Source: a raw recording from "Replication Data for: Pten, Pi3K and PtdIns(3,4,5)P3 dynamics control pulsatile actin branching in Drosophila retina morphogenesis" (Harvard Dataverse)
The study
The authors film live Drosophila retinas (pupal, inferred; exact age not recorded) by confocal microscopy. They compare wild-type eyes with eyes in which Pten, Pi3K or Rac is altered, using reporters of junctions, F-actin, myosin II, PIP3 and several regulators. Pi3K makes PIP3 and Pten removes it.

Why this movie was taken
It is one recording of many, a wild-type eye with the myosin II reporter; pten3 mutant eyes were filmed with the same reporter. Single face-on panel; grey is Sqh::GFP (myosin II regulatory light chain). In general, each ommatidium shows four cone cells inside two primary pigment cells, surrounded by lattice cells and bristles. 60 frames, 60 s apart, 0 to 59 min; 0.135 µm per pixel; no printed clock or scale bar. No stimulus is recorded. Frames are z-aligned, Gaussian-smoothed, z-projected and drift-corrected, so depth and original drift cannot be read; black margins are padding. The eye is curved and the slab thin: dark edges, changes in visible area or overall fading may be focus drift or bleaching, and whole-field jumps are probably stage, focus or animal movement.
Question the movie was meant to answer (inferred): where is myosin II in the wild-type retina, and do its level, its distribution or the cell contacts change over about an hour?

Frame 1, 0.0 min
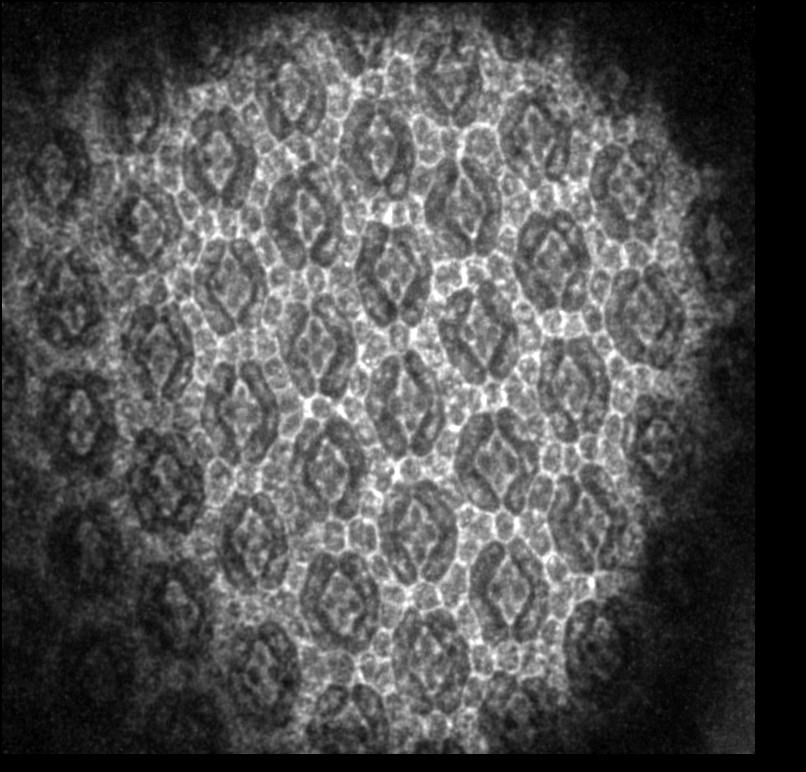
The Drosophila retina is an epithelium in which repeated cell groups share a contractile surface. Each ommatidium has four cone cells enclosed by two primary pigment cells, and lattice cells and bristle groups fill the spaces between neighbouring units. Myosin II pulls on actin filaments to tense junctions and the apical cortex, while adhesion and actin-driven protrusion oppose or redirect that pull. In other studies of this tissue, lattice cell contacts shorten and lengthen repeatedly as contractile and protrusive actin networks alternate.

This wild-type eye is already well patterned: paired primary cells wrap nearly every cone cell diamond in focus, and lattice cells form narrow chains between ommatidia. Sqh::GFP is strongest in the lattice, outlining its small cells and concentrating at some contacts and corners, with weaker mottled signal across their apical surfaces. It also outlines the cone cell group, in line with fixed and live wild-type eyes in which myosin is about twofold higher where cone cells meet primary cells than between cone cells (PMC5443664). The primary cells' broad apical surfaces hold the least, though not none. The uneven lattice signal probably means that contractile load differs between contacts, but Sqh::GFP shows where myosin is, not its phosphorylation or force. The fading toward the eye's margin probably reflects its curvature.

The next hour tests whether this pattern is stable or pulses, and whether contacts change with it. It gives a baseline for pten3 eyes.

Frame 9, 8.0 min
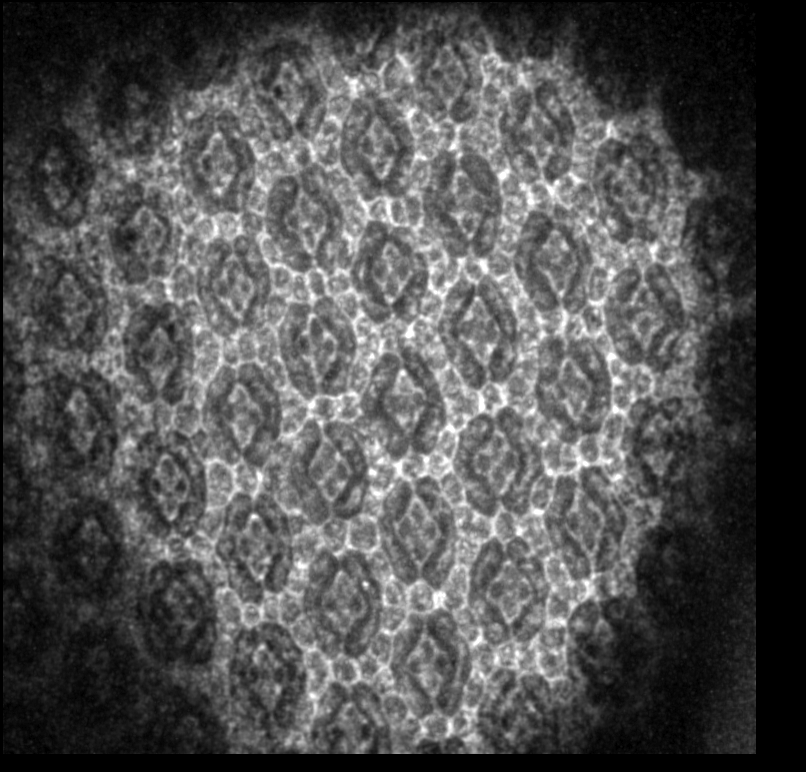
The lattice keeps its cell arrangement while its myosin is repeatedly redistributed, which fits a contractile network that turns over quickly within a stable pattern. Over eight minutes, Sqh::GFP brightens and dims at individual lattice contacts and corners, often from one minute to the next. Some strong accumulations at the start are weaker now, while lattice cells elsewhere have gained brighter edges. Cone cell outlines also sharpen and soften, and neighbouring ommatidia do so at different times. A whole-field focus jump would not readily explain such local differences, although small focus changes across the curved eye could contribute.

Probably, myosin filaments assemble, pull and disassemble in separate cells, so local tension rises and relaxes without a net pull in one direction. Small lattice cells change outline slightly, but I cannot follow a clear neighbour exchange, and primary cells still enclose the cone groups with little apical myosin. A regular pulse period is not established from this interval.

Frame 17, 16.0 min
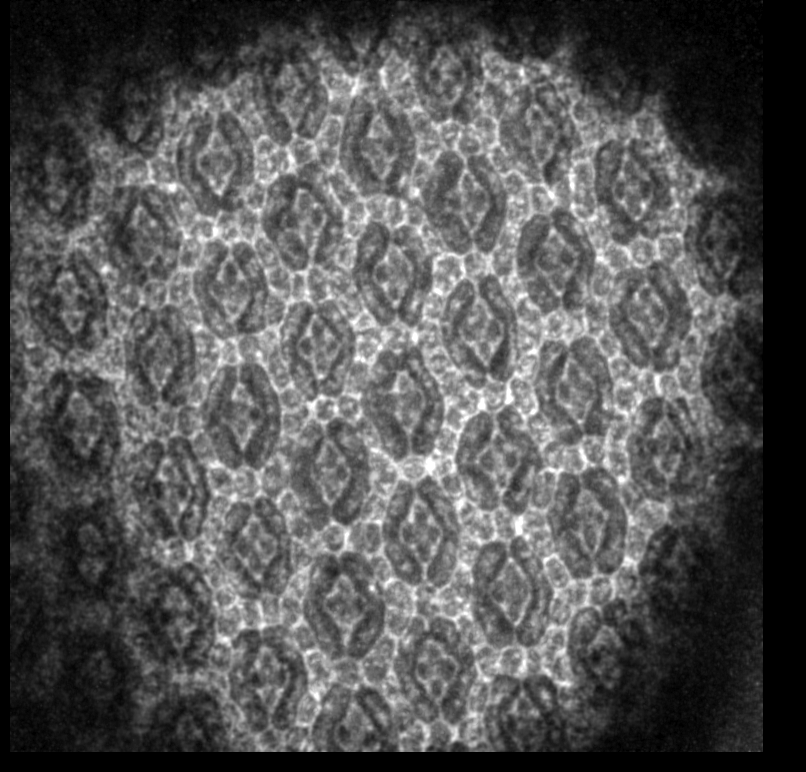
The lattice keeps cycling myosin through the same contacts, and some of these contacts stay loaded far longer than others. At several short contacts near the tips of ommatidia, Sqh::GFP is bright at both 8 and 16 minutes; one of them, beside a small lattice cell just right of the eye's centre, is bright in nearly every frame between. At neighbouring contacts it rises and falls within a minute or two. Beneath the central ommatidium, two contacts flank one lattice cell, and by 16 minutes the one that was weaker at the start has become the brighter. In one lattice group beside the right margin, strong edges at 8 to 9 minutes weaken, a single contact brightens by 12 minutes, and the group is dimmer at 16.

This suggests that some contacts are favoured sites for myosin recruitment even as the filaments there turn over, probably through local Rho activity, which this reporter does not show. Lattice cell surfaces also carry shifting mottled signal, so the apical cortex may pulse as well as the junctions. Cone cell outlines vary between ommatidia without a shared rhythm. The primary cells stay low in myosin, and I see no sustained contact loss or neighbour exchange. Changes at the eye's edge could be focus.

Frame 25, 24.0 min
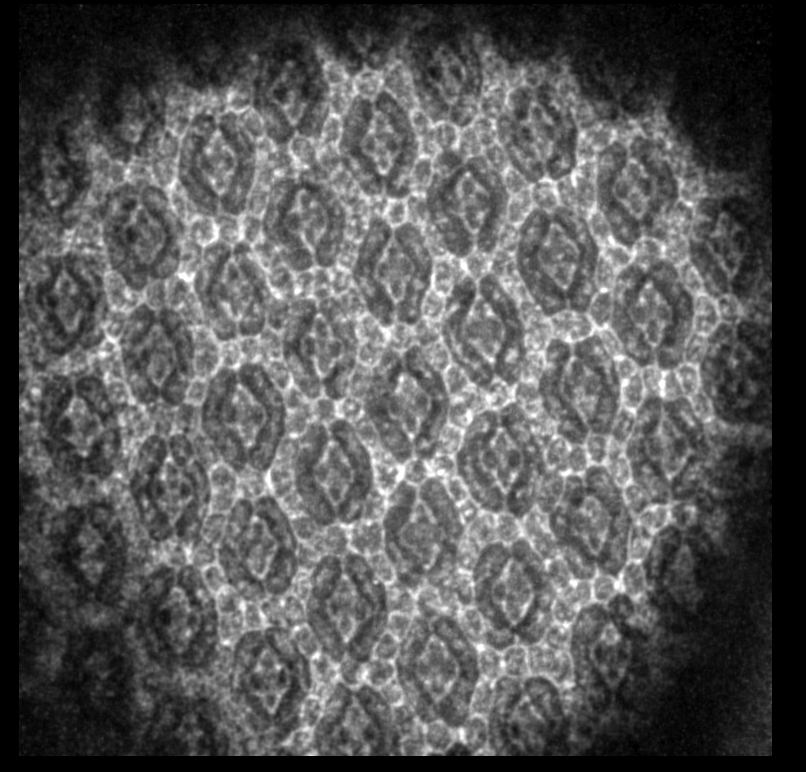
The lattice is still recruiting myosin without rearranging its cells, and while most episodes are brief, a few contacts now hold their load throughout. Beneath the central ommatidium, the contact that was bright at 16 minutes is bright in every frame to 24. In a lattice group near the right margin, a short contact that was bright at 16 minutes likewise stays bright to 24. Turnover at these sites is probably balanced by steady recruitment, so tension there may persist while neighbours cycle.

One cone cell group also stands out. In an ommatidium near the centre of the eye, Sqh::GFP gathers over the upper part of the group at about 20 minutes, drops at 21 and is partly restored from 22 to 24, and this group already carried somewhat more signal than most of its neighbours. Those neighbours do not follow, so a focus shift is a poor explanation. This is probably a medial apical pool, and pulsatile medial myosin has been seen in cone cells of other retinas (PMC8180261), but the cone group shows no clear shrinkage. In the next ommatidium, by contrast, a spot on the cone cell outline appears at 23 minutes and is gone a minute later.

Primary cells stay myosin-poor, and I can follow no lasting contact loss.

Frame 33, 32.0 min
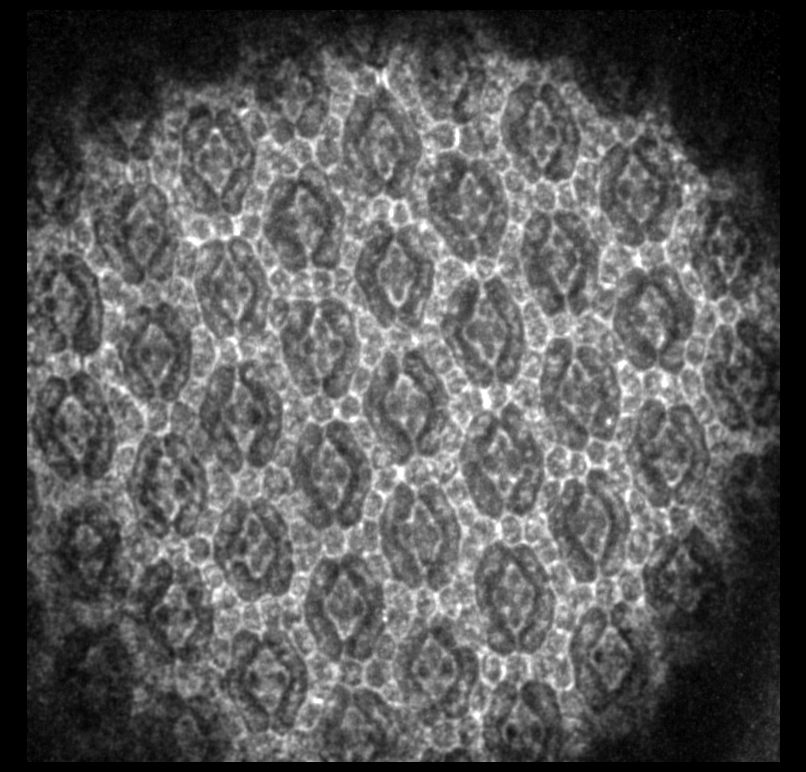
The lattice keeps loading myosin onto separate contacts, mostly for a few minutes at a time, and its cell arrangement holds. Beside one ommatidium near the eye's upper left edge, a short pair of lattice contacts is bright from 27 to 29 minutes and weaker by 31. Between two ommatidia just inward of it, Sqh::GFP flickers among the small lattice cells, then gathers into brighter contacts at 31 and 32. Another contact, at the tip of an ommatidium near the top, also becomes prominent by 31 to 32. These sites peak at different times, so each cell or contact probably controls its own actomyosin assembly, although focus may contribute at the edge.

Beneath the central ommatidium, the contact that had been loaded since about 16 minutes fades after 26, and by 32 the contact on the opposite side of the same small cell is the bright one. The load therefore moves between two junctions of one cell. The right-margin contact, by contrast, is still bright at 32.

The cone group that held myosin at 24 minutes dims around 28 and recovers by 31 to 32, now mainly along its upper outline, which fits recurrent recruitment, not a steady pool. Primary cells stay myosin-poor, and I can follow no completed neighbour exchange.

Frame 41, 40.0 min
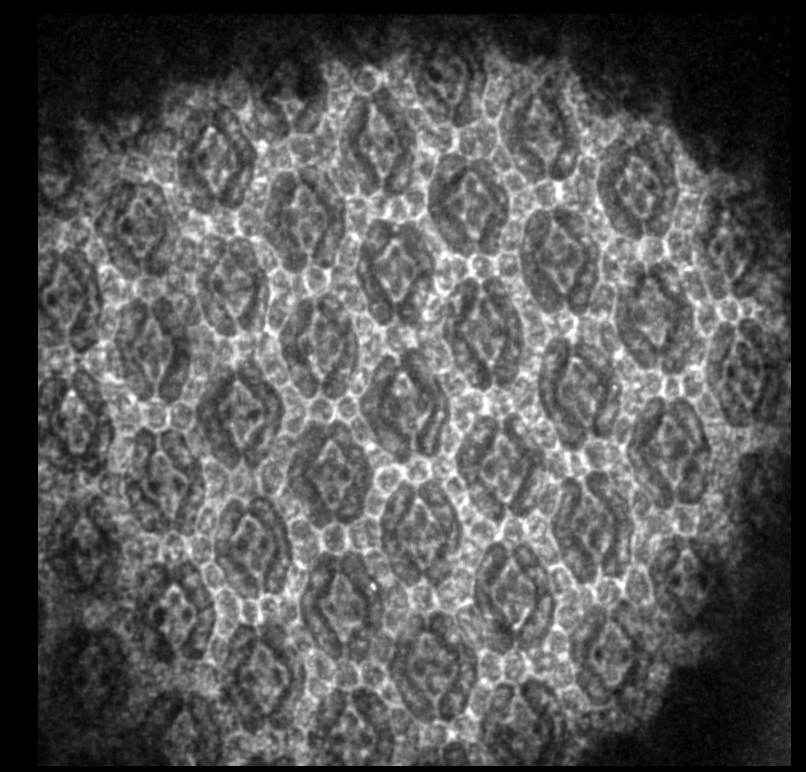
Lattice cells are still loading and clearing myosin contact by contact, but the strongest sites now hold it for many minutes. Between two stacked ommatidia left of the eye's centre, a short contact is raised from about 31 minutes, peaks at 35 to 37 and is dimmer and patchier by 40, while neighbouring lattice groups do not dim together. To the lower right of the central ommatidium, a contact beside another ommatidium's tip loads by 34, stays intense to 38 and only eases by 40. Filaments probably assemble at such contacts faster than they come apart for several minutes, with no net loss of contact that I can confirm.

Beneath the central ommatidium, the contact that was bright at 32 minutes dips at 36 and is intense again from 37 to 40, while the two lattice cells that share it look rounder, with thinner outlines elsewhere. Myosin is thus concentrated at the junction between them as the rest of their perimeter appears to relax, though small focus shifts could also change these outlines. The bright contact near the top of the eye has faded. One lower cone group gains a bright outline segment at 40, too new to call lasting. Primary cells remain myosin-poor, and the lattice arrangement holds.

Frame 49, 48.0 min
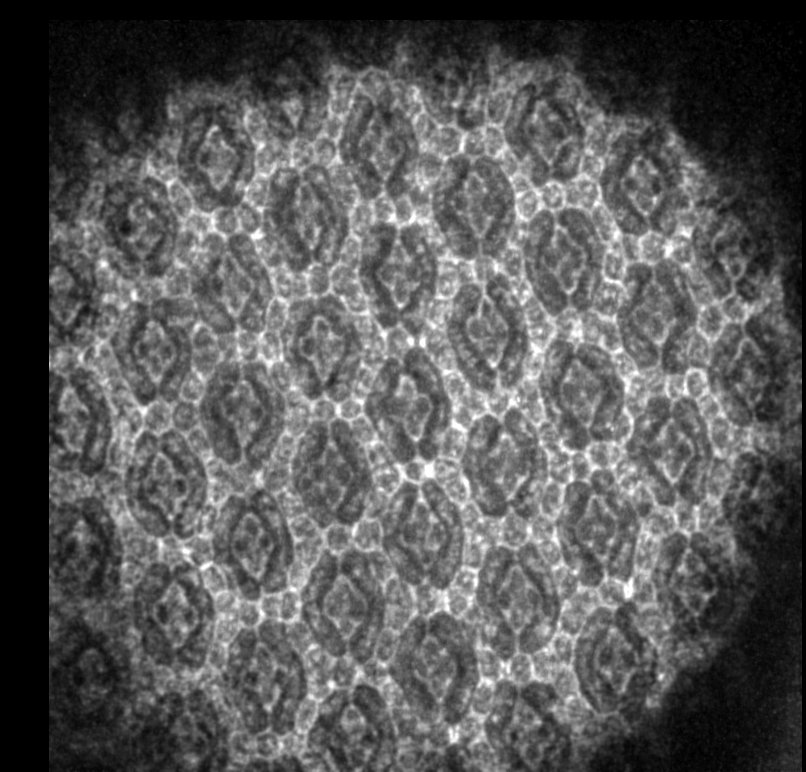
Lattice cells shift myosin between contacts of the same cell, so the network moves tension around without building it up everywhere. Beneath the central ommatidium, the contact that was intense at 40 minutes stays so to 43 and then weakens, while the contact on the opposite side of the same small cell loads from 44 and is the brightest by 48. At the next tip above, two bright contacts flanking a narrow cell build from about 45 and are sharp at 47 to 48. In a group to the lower right, one lattice cell shows a broad, rounded outline from 42 to 47, probably apical expansion while its contacts are evenly loaded.

Between two stacked ommatidia left of centre, the contact that peaked at 35 to 37 minutes brightens again at 41 to 42 but is lost by 44. Another contact near the lower right of the eye is strong at 48, so sites still peak separately.

The ommatidia have also slowly spread: the spacing between neighbours is about 2 to 3% greater than at the start, and each ommatidium is wider in step. This may be growth of the apical surfaces or flattening of the eye as it is held. The bright cone outline segment noted at 40 has gone. Primary cells remain myosin-poor, and the overall lattice pattern holds.

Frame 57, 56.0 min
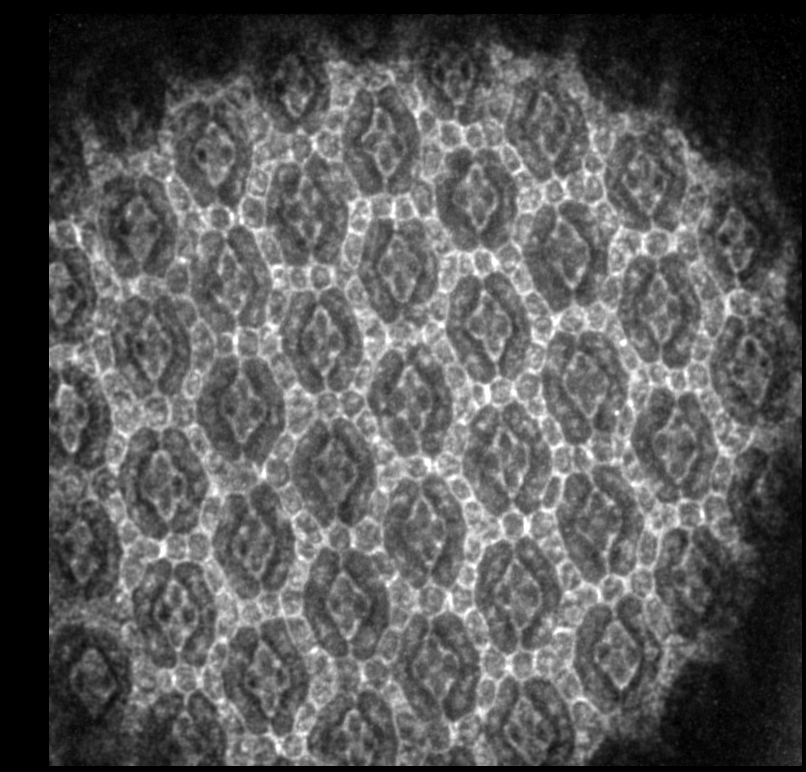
Lattice cells go on redistributing myosin one small group at a time until about 54 minutes, when the pace of change falls across the whole eye. Just right of the eye's centre, between two stacked ommatidia, Sqh::GFP is mottled across the lattice cells at 48, and one of the two contacts flanking a rounded cell is nearly lost at 51 to 53; by 54 to 56 both are bright. Probably myosin moves between medial network and junctions, although focus may contribute. One ommatidium to the lower right, a bright branched contact at 49 gives way to larger, evenly outlined cells at 52 to 53, which look more compact again at 56, as in brief contraction and re-expansion.

Beneath the central ommatidium, the contact that loaded from 44 minutes stays intense to 56, while its partner on the other side of the cell fades. The pair of contacts at the tip above lasts to 52 and weakens at 53.

From 54 to 56 minutes, minute-to-minute change drops by about a third in lattice, cone and primary cells together. The tissue's slow drift reverses at the same time, so a change in the animal, its mounting or the timing of frames is as likely as a true calming of actomyosin. Primary cells remain myosin-poor, and I can confirm no neighbour exchange.

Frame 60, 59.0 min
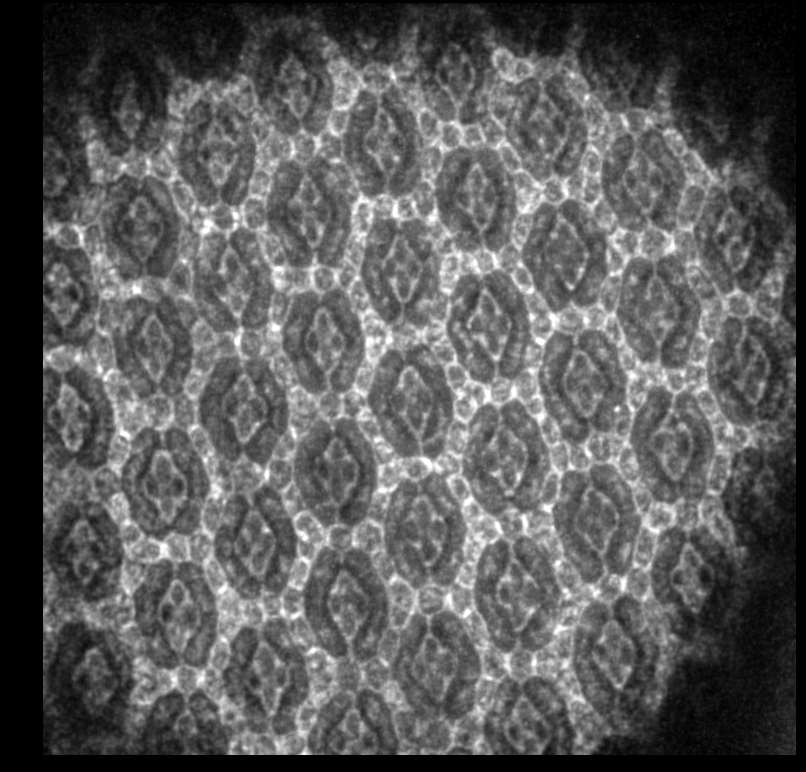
Lattice myosin now changes slowly, so contacts loaded at 56 minutes keep their load to the end. The two bright contacts flanking the rounded cell just right of centre are still bright at 59, two contacts at the next lattice group below also stay bright, and the contact beneath the central ommatidium remains intense. Minute-to-minute change is about 40% lower than during the first 53 minutes in lattice, cone and primary cells alike. Myosin filaments may be turning over more slowly, but the fall is shared by all three cell types and began as the tissue's drift reversed, so a change in the animal's state or in recording could also produce it.

More lattice outlines appear at the upper right margin, where the eye is moving into the imaged slab. One cone group near there holds stronger myosin spots along its lower outline, while others do not match it.

Primary cells remain myosin-poor. Over the hour, myosin turned over locally in the wild-type lattice without obvious net accumulation or a confirmed neighbour exchange, while the spacing between ommatidia grew by about 3%, from 14.1 to 14.6 µm. Growth or flattening of the eye could explain that spread. Whether pten3 eyes differ cannot be judged here.

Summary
The wild-type retina holds a stable cell pattern while its lattice cells continually redistribute myosin II. Myosin pulls on actin to tense junctions and apical surfaces, and a contact's load can change as filaments assemble and disassemble. At 0 min, Sqh::GFP is strongest in the lattice, outlines the cone cells and is lowest over the primary pigment cells. By 8 min, individual contacts brighten and dim, often within a minute or two, yet a few hold their load much longer: one near the right margin is bright from 15 to 29 min. Left of centre, a contact is raised from 31 min, peaks at 35 to 37, dims at 40, returns at 41 to 42 and is gone by 44. Beneath the central ommatidium, two contacts of one small cell take turns: one leads at 16, the other from about 32 to 43, and the first again from 45 to 59. Probably these are local cycles of tension and relaxation, without a rhythm shared between groups. Ommatidia slowly spread by about 3% over the hour. From 54 min, minute-to-minute change falls by about 40% in all cell types.

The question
The movie answers this partly. The distribution is clear at 0 min and persists to 59: myosin II is high in lattice cells, present on cone cell outlines and lowest, though not absent, across primary cell surfaces. Its local distribution changes repeatedly. Overall signal drifts down slightly, by about 3% on the display scale in lattice and primary cells and about 9% in cone groups; bleaching or focus could explain this, and nothing indicates a net build-up. Contacts change outline, and spacing between ommatidia grows from 14.1 to 14.6 µm, which could be growth or flattening of the eye. I confirmed no lasting contact loss or neighbour exchange; small contacts are too blurred to exclude one. The movie shows neither force nor a comparison with pten3.

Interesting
First, the two contacts flanking one lattice cell beneath the central ommatidium's tip alternate: one is brighter at 0 and 32 min, the other at 16 and 48. Load may pass between junctions of a single cell. I am fairly sure of the alternation at this site, but not of its cause or how general it is; segmenting contacts and imaging a Rho activity sensor with Sqh would test this.

Second, the pace of myosin change falls across the field after 54 min, as the tissue's drift reverses. I am confident of the fall, but not of its origin: actomyosin may have slowed with the animal's state, or frame timing or movement may have changed. Recording time stamps, temperature and an inert membrane marker would separate these.

Third, one cone group near the centre gains myosin around 20 min and from 22 to 26, and again at 31 to 34, while neighbours do not follow; it is also brighter than most of them through much of the movie. Cone cells may regulate contractility independently of the lattice, and pulsatile medial myosin is known in cone cells (PMC8180261). I am moderately sure of the recurrence and unsure of its function; tracking cone area and laser-cutting bright and dim junctions would test whether tension changes.

